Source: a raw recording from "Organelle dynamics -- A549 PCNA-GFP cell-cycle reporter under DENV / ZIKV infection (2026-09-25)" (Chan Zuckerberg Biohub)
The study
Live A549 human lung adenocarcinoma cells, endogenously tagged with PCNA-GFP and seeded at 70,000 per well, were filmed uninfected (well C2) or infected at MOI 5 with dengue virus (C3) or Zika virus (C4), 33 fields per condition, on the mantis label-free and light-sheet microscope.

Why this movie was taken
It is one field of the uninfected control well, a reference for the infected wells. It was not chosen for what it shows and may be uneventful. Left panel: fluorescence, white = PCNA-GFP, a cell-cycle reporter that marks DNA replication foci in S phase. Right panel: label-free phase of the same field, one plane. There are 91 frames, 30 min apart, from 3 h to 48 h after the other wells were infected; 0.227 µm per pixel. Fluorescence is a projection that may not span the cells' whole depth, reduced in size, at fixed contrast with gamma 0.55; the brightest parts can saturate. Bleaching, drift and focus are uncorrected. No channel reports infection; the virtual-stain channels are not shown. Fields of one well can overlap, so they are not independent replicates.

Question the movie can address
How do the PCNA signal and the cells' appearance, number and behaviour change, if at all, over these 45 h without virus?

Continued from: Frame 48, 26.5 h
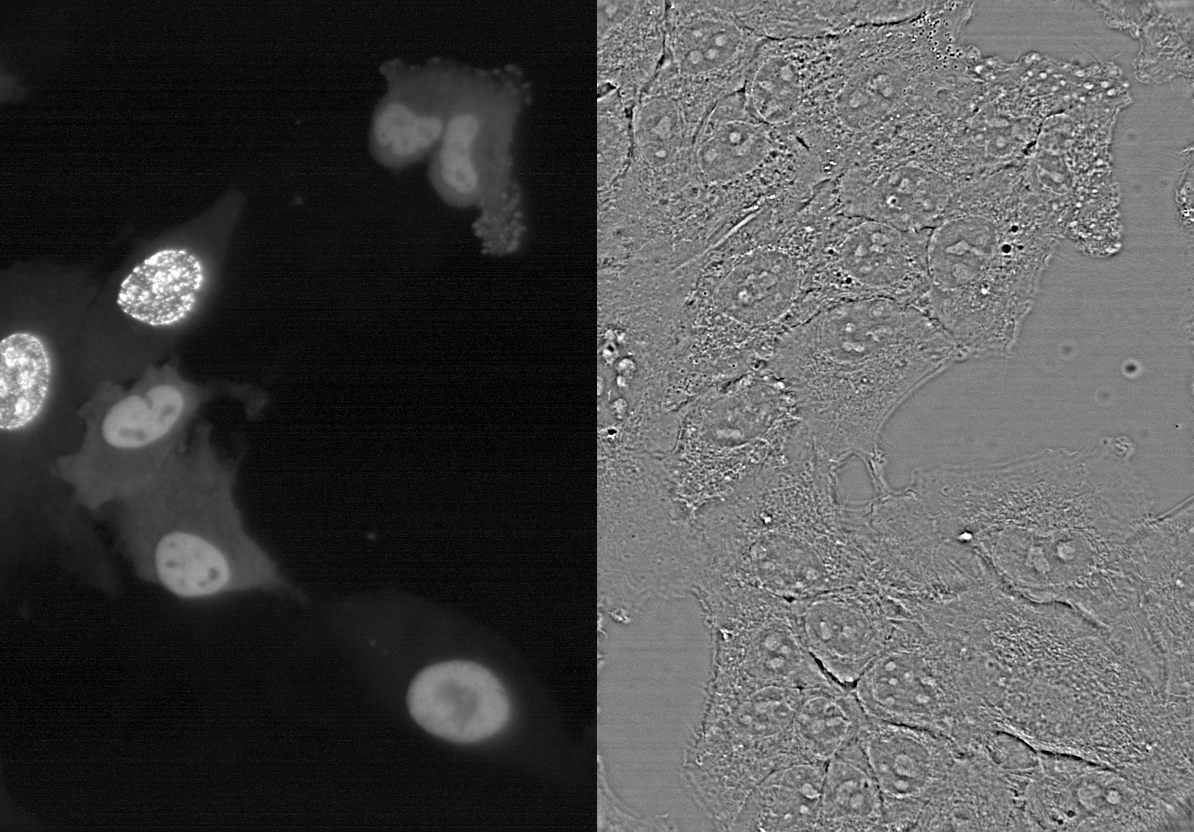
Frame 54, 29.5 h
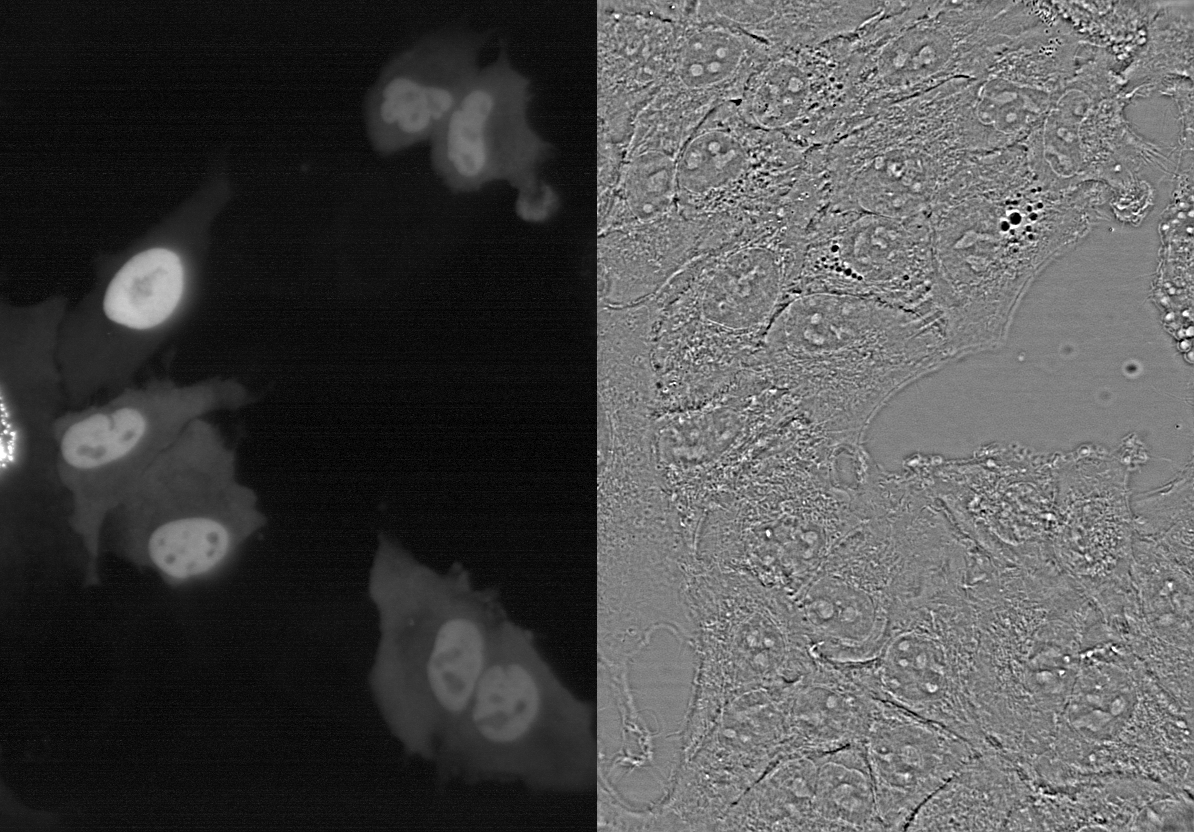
The lower cell completes the mitosis suggested by its leaking PCNA. Within 30 min it forms two rounded, blebbing daughters with no distinct nuclear PCNA. By 27.5 h they have respread, and through 29.5 h PCNA gradually concentrates in two nuclei as import resumes, consistent with early G1. The nuclei lie close together, so complete separation is unproven.

The fully visible upper cell finishes replication quickly: coarse foci at 27 h become a few mainly peripheral spots at 27.5 h, barely detectable remnants at 28 h and diffuse PCNA by 28.5 h. It is now in G2 after an S phase of roughly 13 h. The edge cell still has large foci, compatible with late S, but is leaving view.

A reporter-poor cell beside the gap rounds at 29 h; two granular, flattened cells there at 29.5 h suggest division. Nearby, droplets or vacuoles accumulate in another such cell, possibly lipid storage, so these can appear without virus.

The older sisters remain focus-free at 20.5 h.

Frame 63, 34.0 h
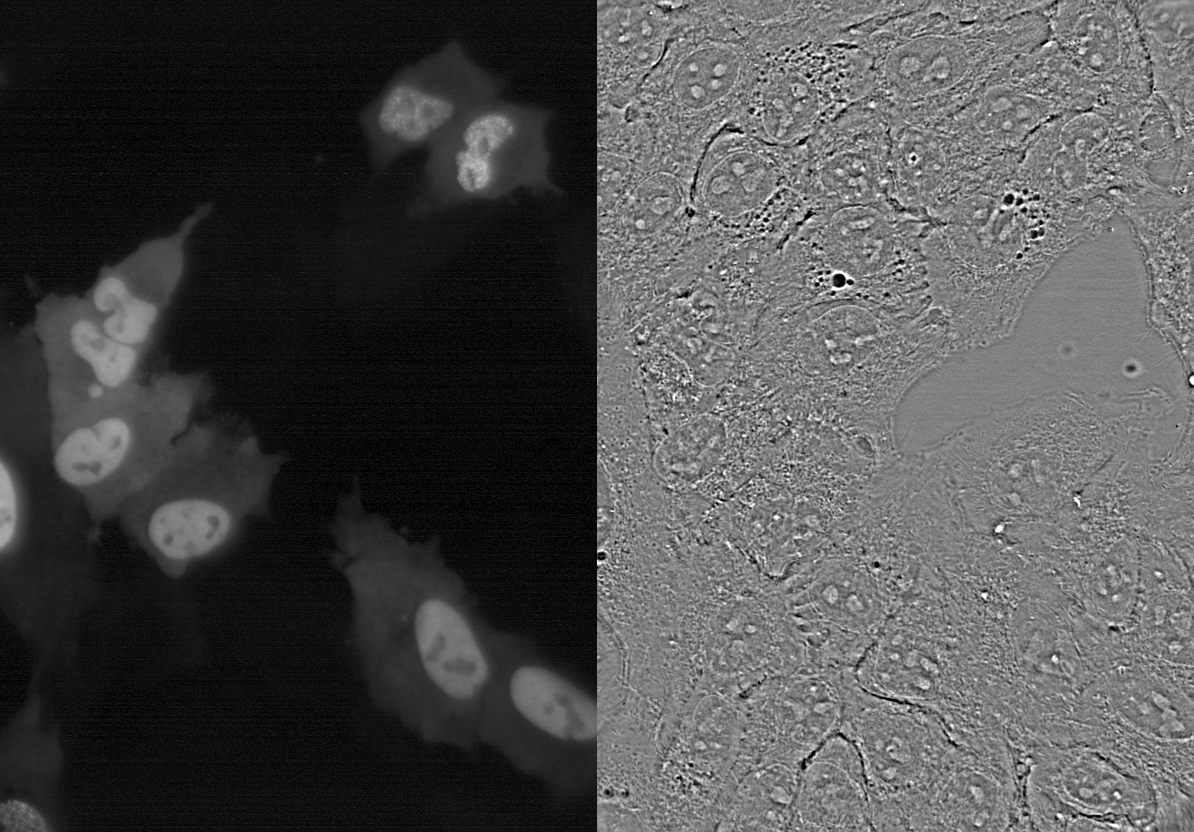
The fully visible upper cell enters mitosis about 1.5 h after its last foci disappeared: PCNA fills the contracted cell at 30 h, it cleaves into two rounded lobes at 30.5 h, and by 31 h two nuclei are importing PCNA again. These become lobed and pressed together, and no boundary now divides their cytoplasm. A small PCNA-containing body appears beside one at 31.5 h and shifts away from it, probably a micronucleus enclosing a missegregated chromosome, so division errors can occur without virus. The edge cell loses its last foci by 31 h and enters G2.

The elongated cell's daughters now start S phase asynchronously, which supports separate cytoplasms, since nuclei sharing one usually start together. One has bright, coarse PCNA clusters by 31.5 h, about 8.5 h after mitosis, becoming more finely speckled by 34 h; the other has foci by 34 h. Other nuclei in this field also began S with such clusters before becoming finer, so this is probably the usual start here rather than damage.

The lower cell's daughter nuclei separate, supporting completed cytokinesis. The older sisters remain focus-free at 25 h, increasingly suggesting quiescence or arrest. Reporter-poor cells also round up, and neighbours spread into the shrinking gap.

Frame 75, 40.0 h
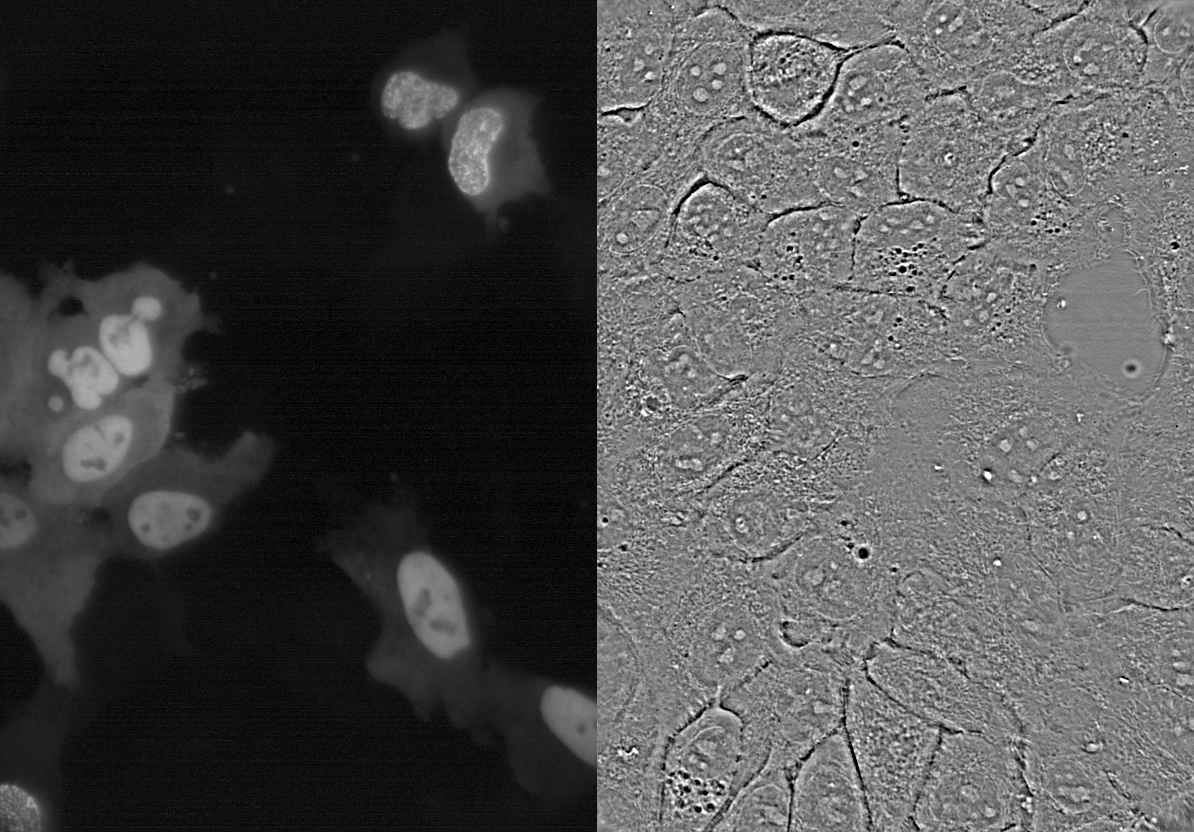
Several cells divide within about an hour around the gap. A reporter-poor cell rounds at 35 h and is two daughters at 35.5 h, when two droplet-bearing neighbours have rounded in turn; all are flattening by 36 h and droplets persist, so droplet-laden cells still enter mitosis. The edge cell divides about 4 h after losing its last foci: PCNA spreads through the cell at 35 h, it blebs at 36 h, and by 37 h it has flattened with PCNA returning to a nucleus. A second daughter is hard to confirm at the field margin.

The elongated cell's daughters both stay in S phase, their PCNA now densely and finely speckled, as expected once many origins are active.

The nuclei formed around 31 h stay misshapen and focus-free. One nuclear lobe narrows into a necked bud, the probable micronucleus persists, and no boundary clearly divides their cytoplasm, so a binucleate cell is possible. The older sisters (about 31 h after division) and the lower cell's daughters (about 13 h) also lack foci.

In the lower group another reporter-poor cell forms two rounded daughters at 39.5 h, and one above is rounded at 40 h. Spreading neighbours nearly close the gap; crowding may now favour longer G1, but replication and mitosis continue.

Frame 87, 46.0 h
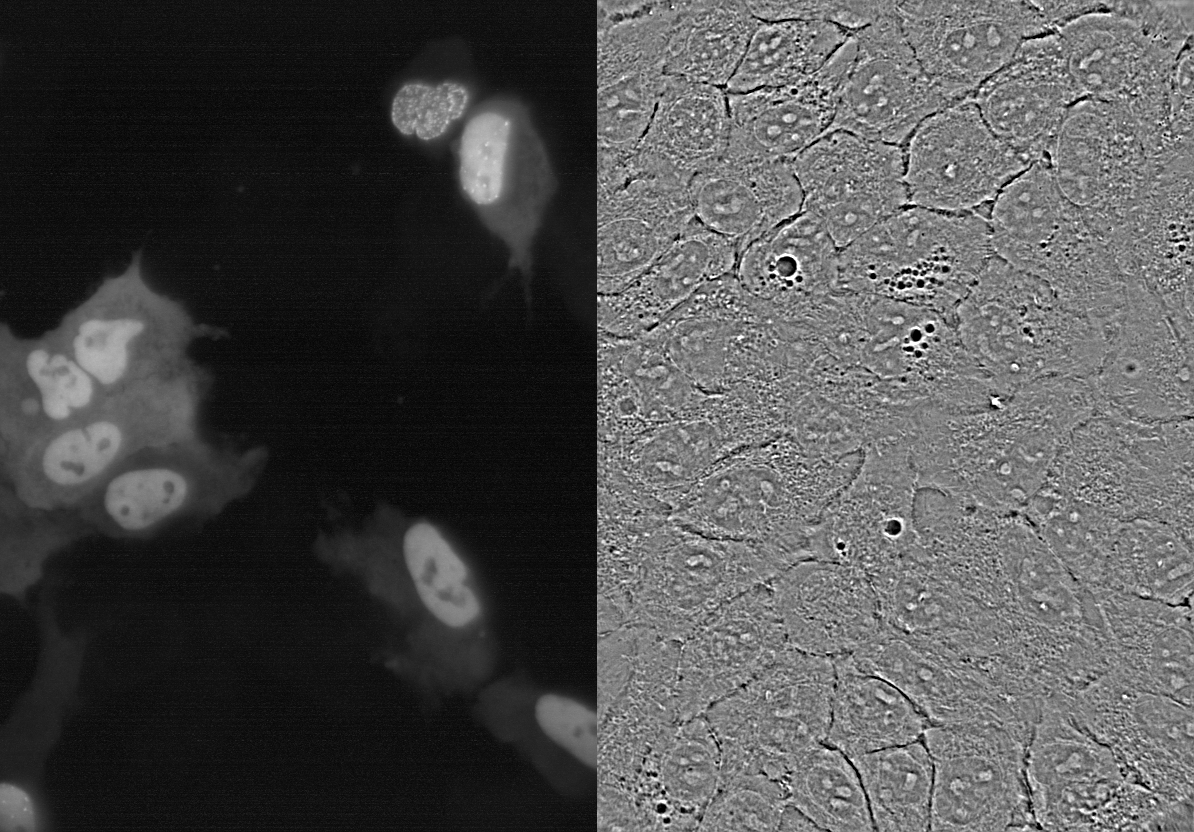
The elongated cell's daughters are completing replication out of step. In one, fine PCNA speckles coarsen from about 43 h into large, bright clusters by 45–45.5 h. By 46 h most PCNA is diffuse, with only a few spots left, so the last clamps are being unloaded after about 14.5 h in S. Its sister still has many foci. A nucleus at the lower field margin clears coarse foci similarly between 45 and 46 h.

The misshapen nucleus formed around 31 h draws its necked bud back into a tapered lobe rather than pinching it off; the separate probable micronucleus persists. These nuclei, the older sisters (about 37 h after division) and the lower cell's daughters (about 19 h) remain focus-free.

Reporter-poor neighbours close the gap by 46 h, yet mitoses continue as the sheet becomes confluent. One cell condenses its chromatin at 43 h, contracts at 43.5 h and is flat again by 44 h; another is rounded at 45 h with a bar of chromatin across it; and a cell carrying a large droplet condenses at 45 h, contracts at 45.5 h and respreads by 46 h. Droplets or vacuoles enlarge in several cells, without virus.

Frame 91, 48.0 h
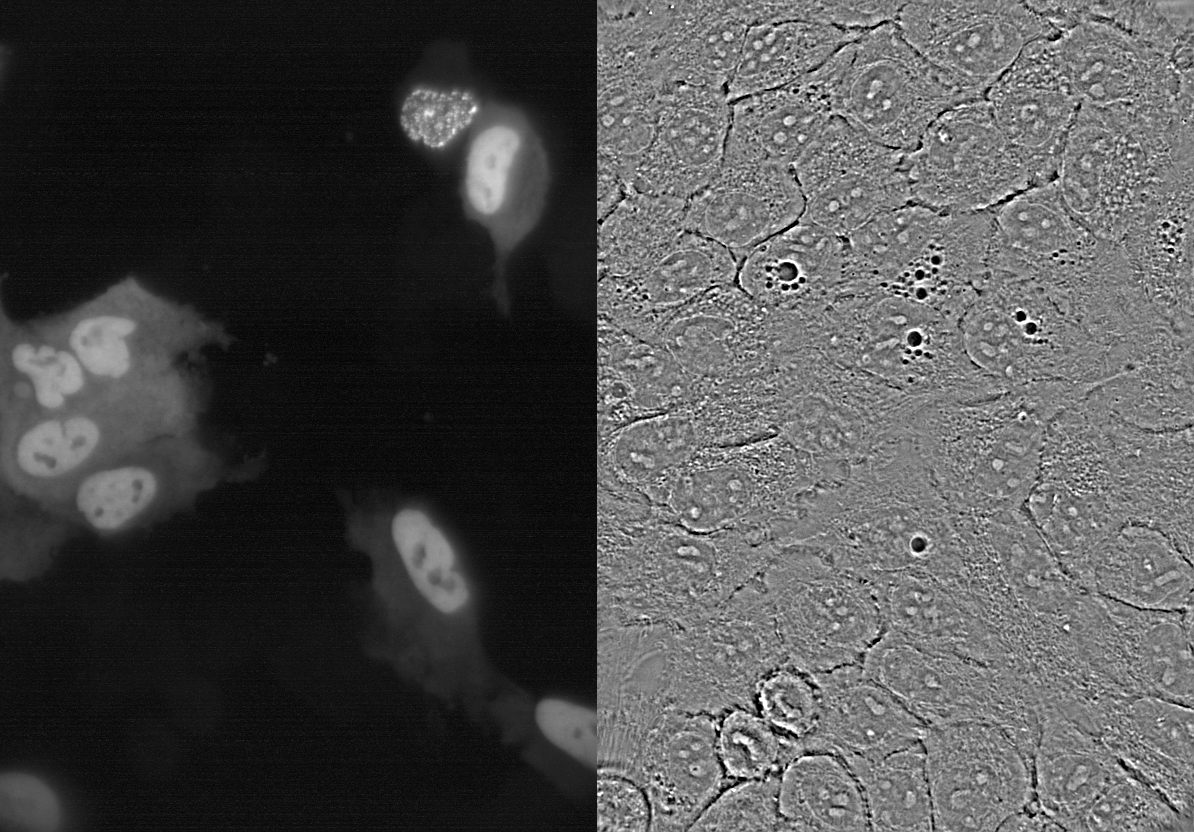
The nucleus at the lower field margin goes from late S into apparent mitosis after a G2 of only about an hour. Its last PCNA foci are gone by 46.5 h and the nucleus is still intact at 47 h. By 47.5 h the cell has withdrawn its long process, leaving retraction fibres on the substrate, and PCNA fills the contracted body without a distinct nucleus, as expected after envelope breakdown. At 48 h it is rounded at the margin, with cleavage not visible. Close by, a reporter-poor cell contracts at 47.5 h and becomes two small rounded daughters by 48 h, so division continues in the closed monolayer.

The elongated cell's more advanced daughter clears its remaining spots by about 46.5 h and enters G2. Its sister's foci merge into fewer, brighter clusters, suggesting late S after about 14 h.

The older sisters (39 h after division), the lower cell's daughters and the misshapen pair remain focus-free. Uninfected cells therefore range from rapid S-to-mitosis progression to prolonged non-replication, alongside occasional abnormal nuclei and droplet accumulation.

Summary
PCNA clamps hold DNA polymerases on the template, so their nuclear foci appear in S phase, disperse in G1 and G2, and give way to cell-wide PCNA when the nuclear envelope breaks down. Uninfected A549 cells ran this cycle asynchronously throughout. The first S-phase cell cleared its foci by 7.5 h and divided at 9 h. Five later S phases lasted roughly 12.5–15 h, including one from about 6 to 21 h and another from 15 to 28 h; HeLa cells averaged about 7 h [PMC3447815]. Foci typically began as clusters, became finer and denser, coarsened again and then cleared within about an hour. G2 ranged from an hour or less to about 5.5 h. Further divisions of reporter-positive cells followed near 23, 27, 30.5 and 36 h. The elongated cell's daughters started S at 31.5 and 34 h; one reached G2 by about 46.5 h while the other was still replicating at 48 h. The daughters born at 9, 27 and 31 h never showed foci again. Reporter-poor cells divided repeatedly, so they must make PCNA and probably lack the tag. Growth and spreading closed the gap by 46 h.

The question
Partly answered. Without virus, PCNA alternates between diffuse signal (3 and 24 h) and foci that form, coarsen and disappear (14, 34 and 48 h), with no single trend across cells. Cells go from sparse groups with about half the field bare at 3 h to a nearly continuous sheet at 48 h, though immigration contributes an unknown share. They flatten, round up to divide and sometimes bleb, and some carry droplets; I saw no clear death. Division persists after closure, shown by the rounded pair at 48 h. Only about ten nuclei are readable by PCNA at the end, several are sisters, and most cells show little reporter. Population cycle fractions, and any slow change in PCNA amount, cannot be measured from one uncorrected field.

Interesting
1. Three sister pairs stayed focus-free for about 39, 21 and 17 h, and within each pair both cells behaved alike, whereas the elongated cell's daughters, and daughters in another field of this well, re-entered S within about 12 h. They may have inherited a signal for quiescence from their mothers: p21-dependent quiescence downstream of replication stress occurs in lung cancer cells with wild-type p53 [PMC11876327]. Crowding or light exposure could contribute. The absence of foci is clear; the cause is a guess. Track many lineages, reduce the light dose, and stain for p21, phospho-Rb and EdU.

2. The nuclei formed around 31 h stayed misshapen beside a small PCNA-containing body, probably a micronucleus, and may share one cell although the mother had cleaved into two lobes. Missegregation and furrow regression could explain this. I am moderately sure of the micronucleus, less of the binucleate state. Label histone, lamin and membrane, and film mitosis at higher time resolution.

3. One reporter-poor cell holds many droplets or vacuoles from 3 h, and others accumulate and enlarge them from about 25.5 h to 48 h; such cells still divide. They may be lipid stores linked to density or nutrient use, and matter because flaviviruses are known to alter lipid droplets. Their growth is clear, their content unknown. Stain with BODIPY and LysoTracker, varying density and medium.

